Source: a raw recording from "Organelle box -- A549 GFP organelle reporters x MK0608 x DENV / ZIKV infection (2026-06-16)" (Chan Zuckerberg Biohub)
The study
Live human A549 lung adenocarcinoma cells, each well carrying one GFP organelle marker and one mCherry virus reporter, are filmed uninfected or infected with dengue (DENV) or Zika virus, with the replication inhibitor MK-0608 or its solvent DMSO.

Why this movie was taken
It is one field of many in a reference collection, not chosen for what it shows. Here cells are given dengue virus and DMSO, without the antiviral. Top left: GFP-G3BP1, a stress-granule marker. Top right: label-free phase, one plane. Bottom left: mCherry pAL40, the DENV sensor; from general knowledge, not the record, such sensors are anchored in the endoplasmic reticulum and move to the nucleus once cut by the viral protease. Bottom right: merge, GFP green, mCherry magenta. Four frames, at 0, 6, 12 and 18 h after the first; filming began a few hours after virus addition, dose not given. Spinning-disk confocal, 0.353 µm per pixel. GFP is a maximum projection that may miss part of the cell depth; gamma is 0.7, bright parts can saturate, and bleaching, drift and focus are uncorrected. Cells can move, divide or detach unseen between frames.

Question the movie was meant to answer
Do the distributions of G3BP1 and the dengue sensor, and the cells themselves, change over 18 h, and if so when and in which cells?

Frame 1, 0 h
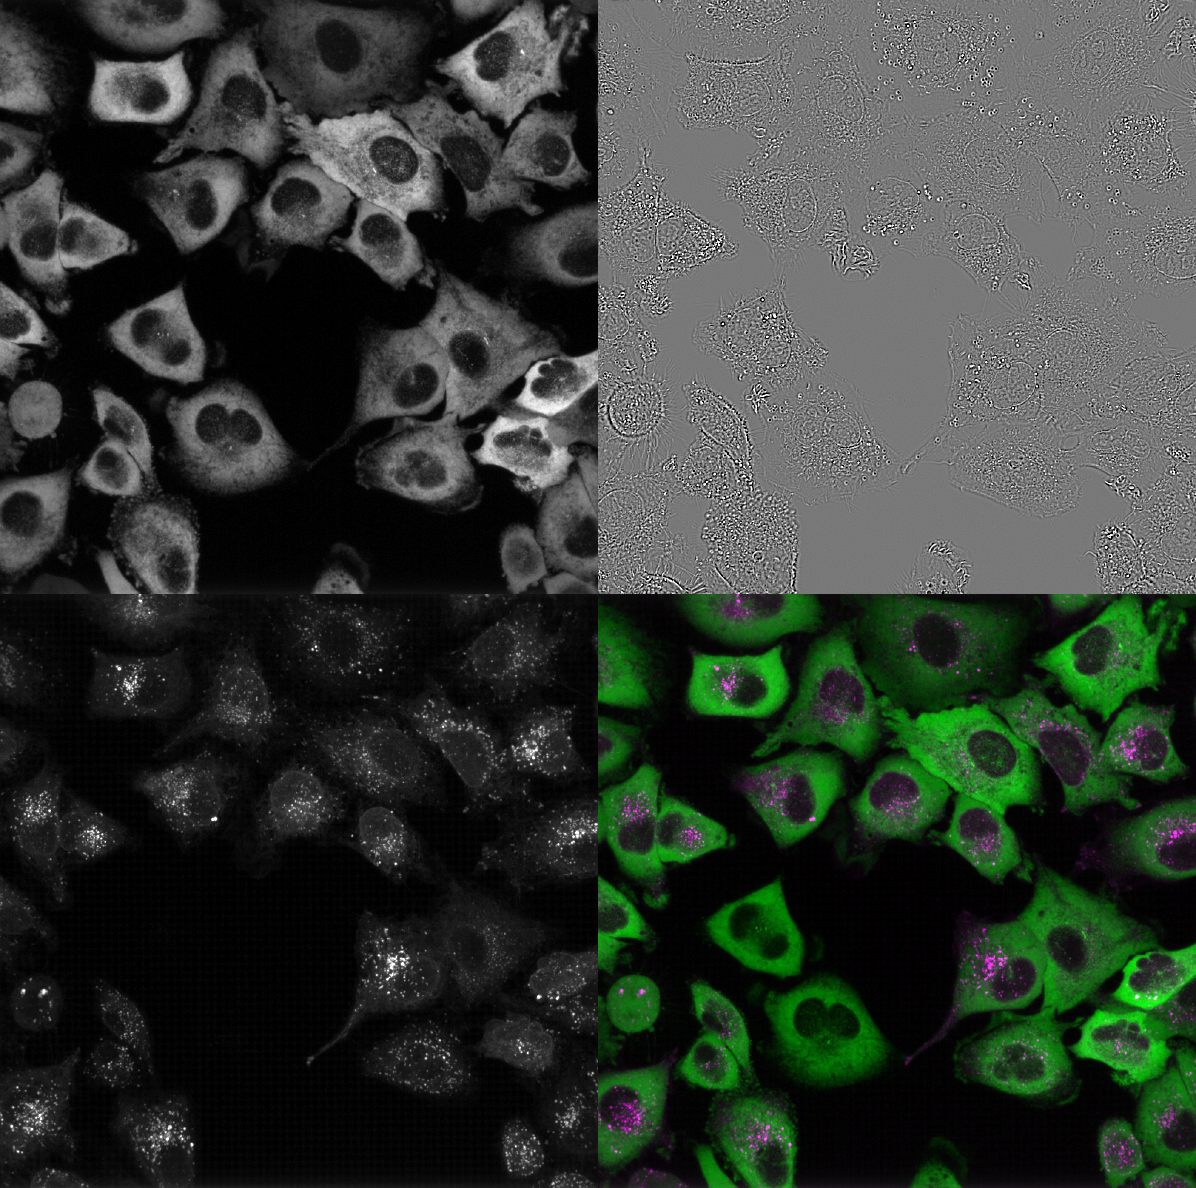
These A549 lung epithelial cells carry two reporters of a dengue infection. G3BP1 is an RNA-binding protein that normally stays dispersed in the cytoplasm. When stress stalls translation, it condenses with untranslated mRNA into stress granules, a response that, in other work, dengue often suppresses (PMC5225315). The sensor should stay on the ER until the viral protease NS2B-3, made once the incoming genome is translated, cuts it and lets mCherry enter the nucleus. With only DMSO present, replication is free to proceed.

For now the cells look largely unstressed, and the sensor looks mostly uncut. G3BP1 fills the cytoplasm and is largely excluded from nuclei, with fine specks in some cells but no clear stress granules. The sensor forms puncta beside the nucleus over a faint haze, and some nuclei show a dim rim or weak interior signal, but none is strongly filled. Uninfected wells show the same puncta and haze, so the puncta are not viral structures; they are probably sensor accumulated in lysosomes, where mCherry resists degradation. Two neighbouring cells, both with two-lobed or paired nuclei, have almost no sensor and so could hide an infection. One rounded cell has G3BP1 throughout, without a nuclear void, so it is probably in mitosis. Entry may already have happened, since virus was added hours ago, but neither reporter would show it.

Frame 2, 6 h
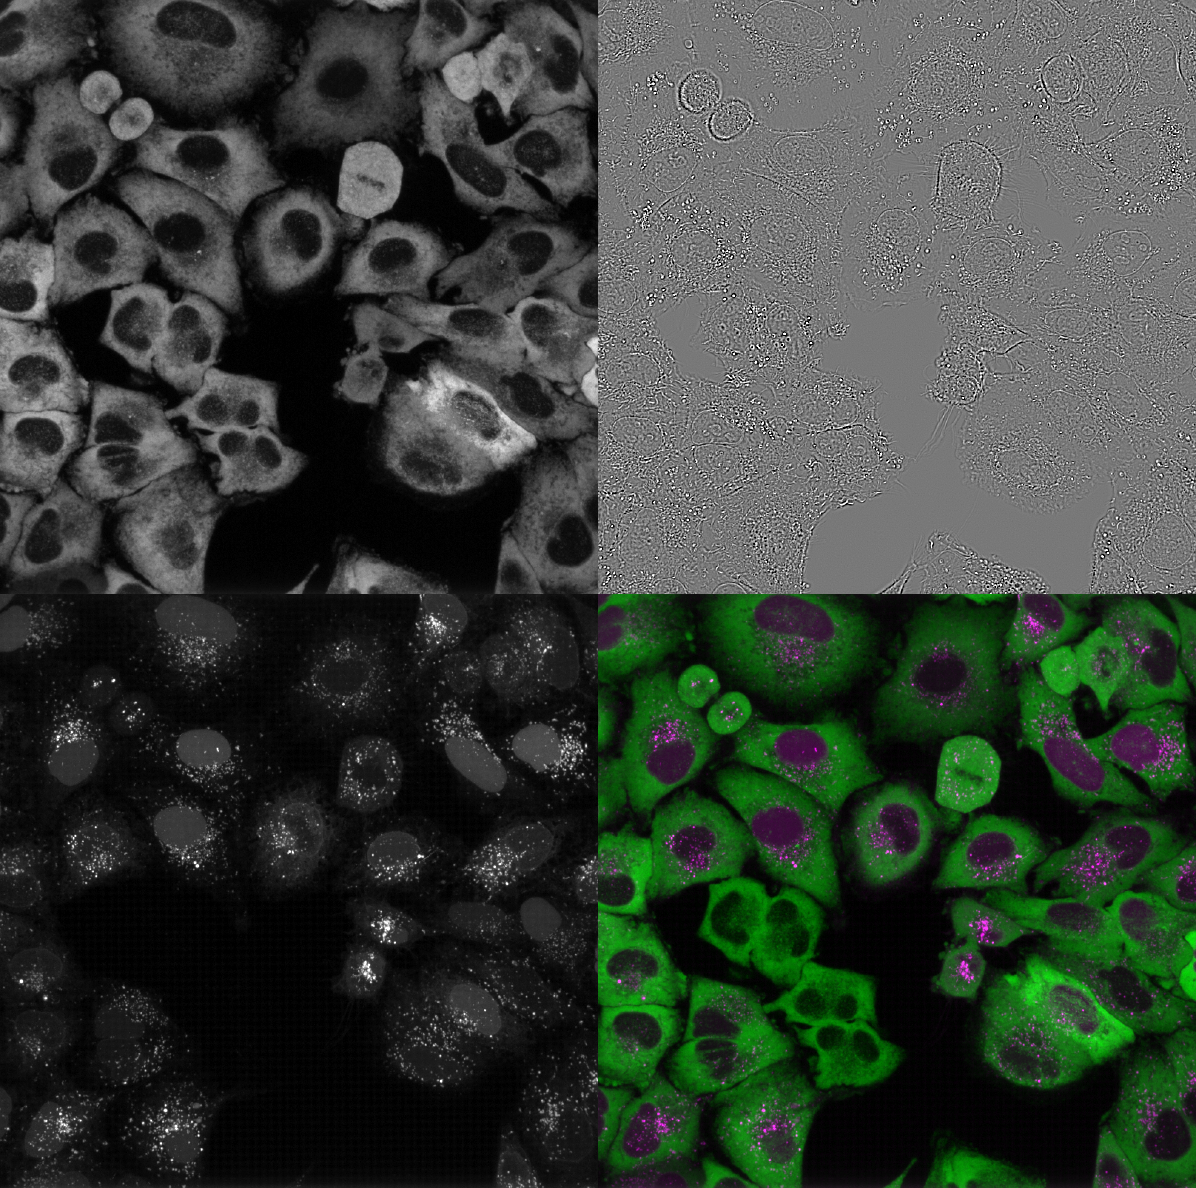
Viral protease has probably become active in many of these cells, so viral genomes are being translated. Where nuclei were dim or only weakly marked at 0 h, the sensor now fills roughly a third or more of them evenly, as expected if NS2B-3 has cut it from the ER and the freed mCherry has been imported. A similar ER-anchored reporter began moving to the nucleus about 8 h after dengue infection in other cells (PMC9640912), which fits this timing. Uninfected wells show no such even filling, so background cleavage is an unlikely explanation. A dengue well given MK-0608 shows none yet either, so visible cleavage this early probably needs protease from newly replicated genomes, not only from the incoming ones. Neighbours with dark or faint nuclei may be uninfected or at an earlier stage. Puncta persist beside filled nuclei, fitting a lysosomal pool separate from the cleavable sensor.

G3BP1 stays dispersed, without clear stress granules, even in cells with filled nuclei. Either translation has not stalled, or the virus is blocking granule assembly; this movie cannot separate the two.

Cells are still cycling: one is in metaphase, its chromosome plate excluding G3BP1, and a rounded pair has probably just divided. Two sensor-poor cells have become four, probably by unseen divisions, and remain unreadable for infection.

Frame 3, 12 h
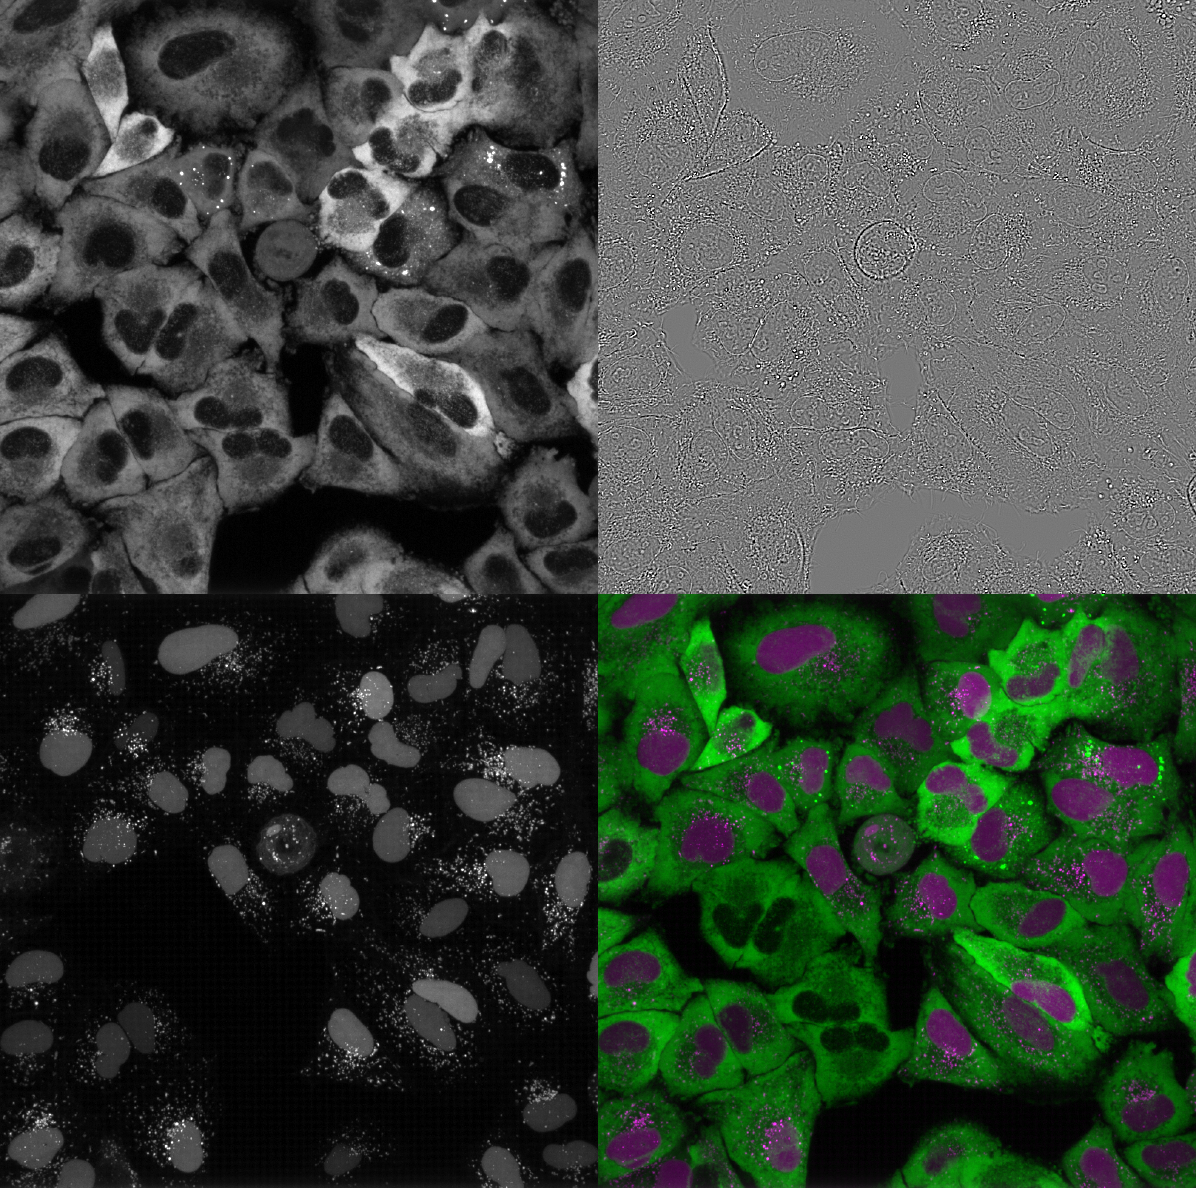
Viral protease is now probably active in nearly every cell able to report it: the sensor fills almost all nuclei outside the sensor-poor group, including several that were dark at 6 h. The faint ER-like haze has largely gone from these cells, as expected if the membrane-bound pool has been cut and imported; uninfected cells keep theirs and their nuclei stay unfilled. Such a broad rise fits staggered progress of early infections better than spread alone. With MK-0608, only a subset of nuclei has filled by this time, so the inhibitor delays the step.

G3BP1 now condenses into bright cytoplasmic foci, probably stress granules, in about four cells, one cut by the field edge. Most neighbours with equally filled nuclei keep it dispersed, so any viral block on granule assembly is incomplete, or only these cells are stalling translation; double-stranded RNA sensing through PKR is one possible trigger.

Several nuclei curve around a rounded zone of grainy, weaker G3BP1. This may be ER gathered for replication, as Zika does beside the nucleus in other cells (PMC10754076). Nuclear shape alone is not evidence of it, because lobed and indented nuclei are as common in uninfected wells; the sensor-poor cells' lobed nuclei therefore do not reveal whether they are infected.

One rounded cell with sensor throughout and a faint plate excluding G3BP1 is probably in mitosis. The cell in its place at 6 h had an unfilled nucleus, so its sensor may simply be uncut, though mitosis would also disperse a freed nuclear pool. Cells have also spread into the gap.

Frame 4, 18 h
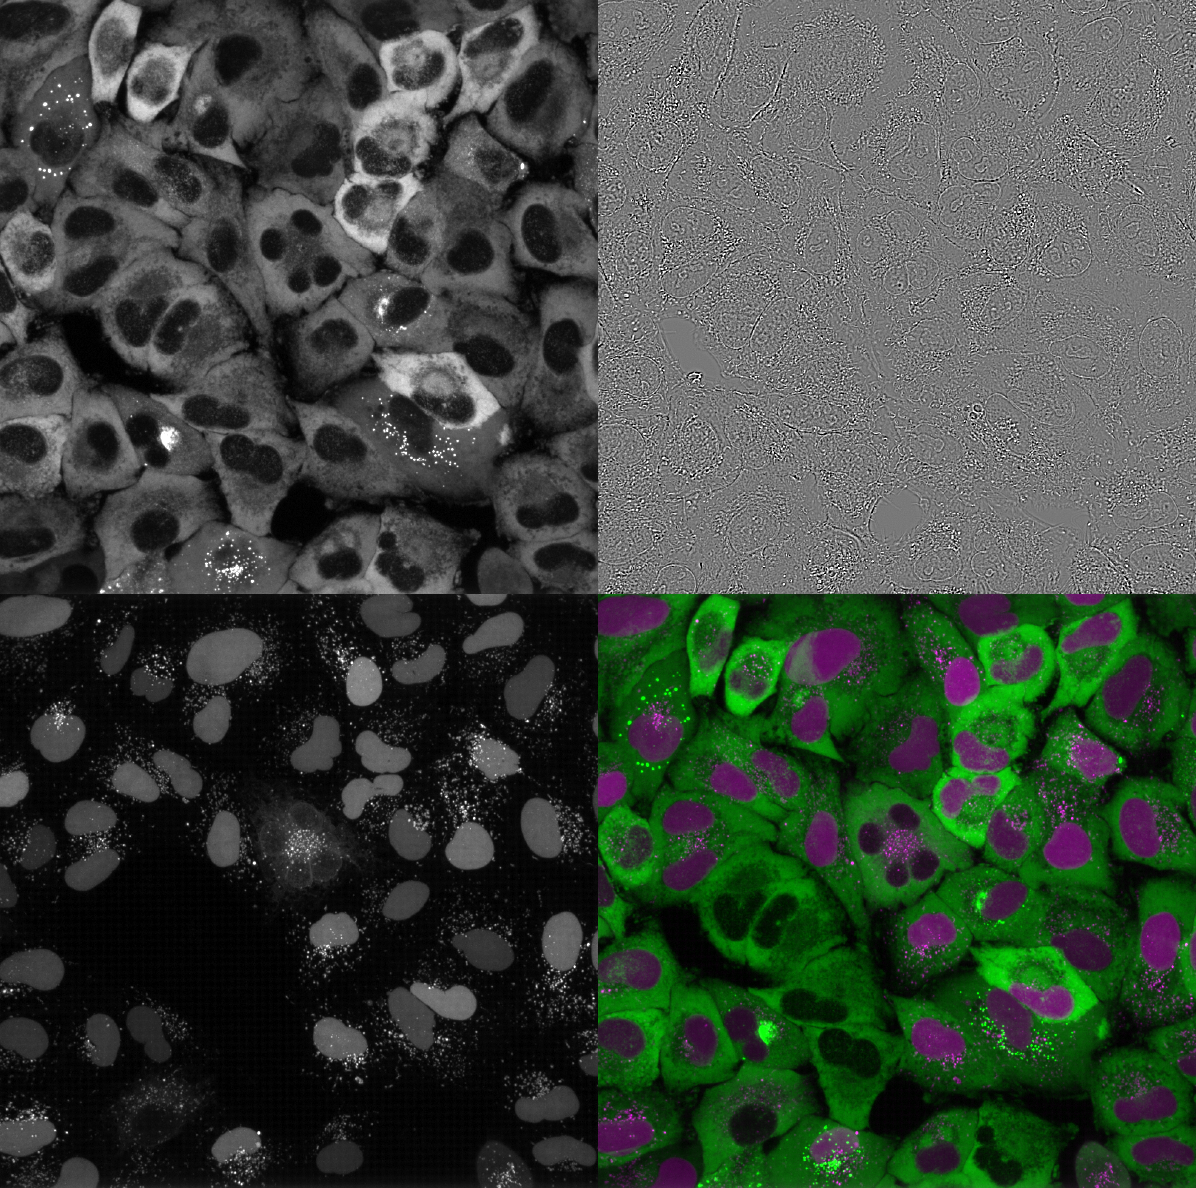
G3BP1 condensation now looks transient and out of step between cells. Of the four cells with bright foci at 12 h, two have returned to dispersed G3BP1, and the one at the field edge cannot be followed. The third followed cell has probably contracted: a shrunken cell with a jagged, filled nucleus in its place keeps only a small cluster at its margin, so condensation may have preceded injury there. About six or seven other cells now hold foci, most with filled nuclei, and several of these were dispersed at 12 h. In other work dengue induced a few sporadically oscillating stress granules in liver cells (PMC5225315), and hepatitis C drives cycles of assembly and dissolution (PMC4996823); something similar may occur here, though six-hour sampling cannot resolve it. Uninfected wells show no comparable set of foci-bearing cells, so the response is probably linked to infection.

The rounded cell has probably left mitosis without dividing normally: a spread cell in its place has four separate nuclei, suggesting faulty chromosome segregation and failed cytokinesis. Its sensor lies in an ER-like haze with nuclear rims, while the nuclei stay dark. Freed mCherry should have been reimported, so this sensor is probably largely uncut.

Most other reporting nuclei remain filled, and one cell still unfilled at 12 h has probably filled since, a late arrival at protease activity. Another rounded cell with sensor throughout is probably in mitosis, so some cells still cycle. Gaps have shrunk little since 12 h, and there is no widespread death.

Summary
Dengue's translated genome yields the NS2B-3 protease, which should cut the ER-anchored sensor and let mCherry enter the nucleus; G3BP1 reports whether cells condense stalled mRNA into stress granules. At 0 h the sensor was mostly perinuclear puncta and faint haze, no nucleus was strongly filled, and G3BP1 was dispersed. By 6 h a third or more of nuclei were filled, and by 12 h almost all in cells with readable sensor, while their cytoplasmic haze faded. This probably reflects staggered early infections reaching protease activity. Uninfected wells show no such filling over 18 h, and with MK-0608 filling appears only by 12 h and in fewer cells, so the change depends on virus and is delayed when replication is inhibited. At 18 h most nuclei stayed filled; at least two cells kept sensor haze around dark nuclei.

G3BP1 responded later and in few cells: about four held bright foci at 12 h, then six or seven others at 18 h. Two of the first had dispersed theirs, and one had probably contracted. Meanwhile cells divided and spread, covering about 57% of the field at 0 h and 86% at 18 h, without widespread death.

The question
Largely answered. Sensor redistribution is clear: it begins between 0 and 6 h in a subset and reaches almost all reporting cells by 12 h. The uninfected and MK-0608 wells make dengue its likely cause. G3BP1 condensation first appears at 12 h and involves a changing minority at 18 h, mostly with filled nuclei. As filled nuclei are near universal by then, that overlap says little about cause within this field, but uninfected wells show at most isolated specks, the MK-0608 well shows foci in only a few cells at 18 h, and a second field of this well shows the same rise. The layer becomes more confluent, mostly before 12 h, as it also does without virus. Nuclear lobing is as common in uninfected wells, so it is not a response to dengue. The comparison rests on a few fields per condition, sensor-poor cells are unreadable, and six-hour gaps and cell movement limit tracking.

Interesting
1. G3BP1 takes different forms at 18 h: scattered foci in some cells, a large clump beside the nucleus in others, and both recur in a second field of this well. The clump could be fused granules or a misfolded-protein aggregate. Condensation is certain, its identity moderately so. Test with cycloheximide, which should dissolve true granules, eIF3 and poly(A) staining, PKR knockout and minute-scale imaging.

2. Some nuclei cup rounded zones of grainy, weaker G3BP1, clearest in G3BP1-bright cells. These may be remodelled ER with replication sites, but a Golgi or centrosomal region, or overexpression, could look similar, and uninfected cells also have lobed nuclei and grainy, less sharply bounded zones beside them. Confidence is low. Test with NS3, double-stranded RNA and ER staining, scored blind against uninfected and MK-0608 wells.

3. The 12 h mitotic cell probably became the four-nucleus cell, and both it and the unfilled cell in its place at 6 h seem uncut. It may have escaped infection or lagged; faulty mitosis could be unrelated, as multinucleate cells also occur in uninfected wells. Confidence is moderate for lineage, low for cause. Test by frequent imaging with a DNA dye, then NS3 staining.

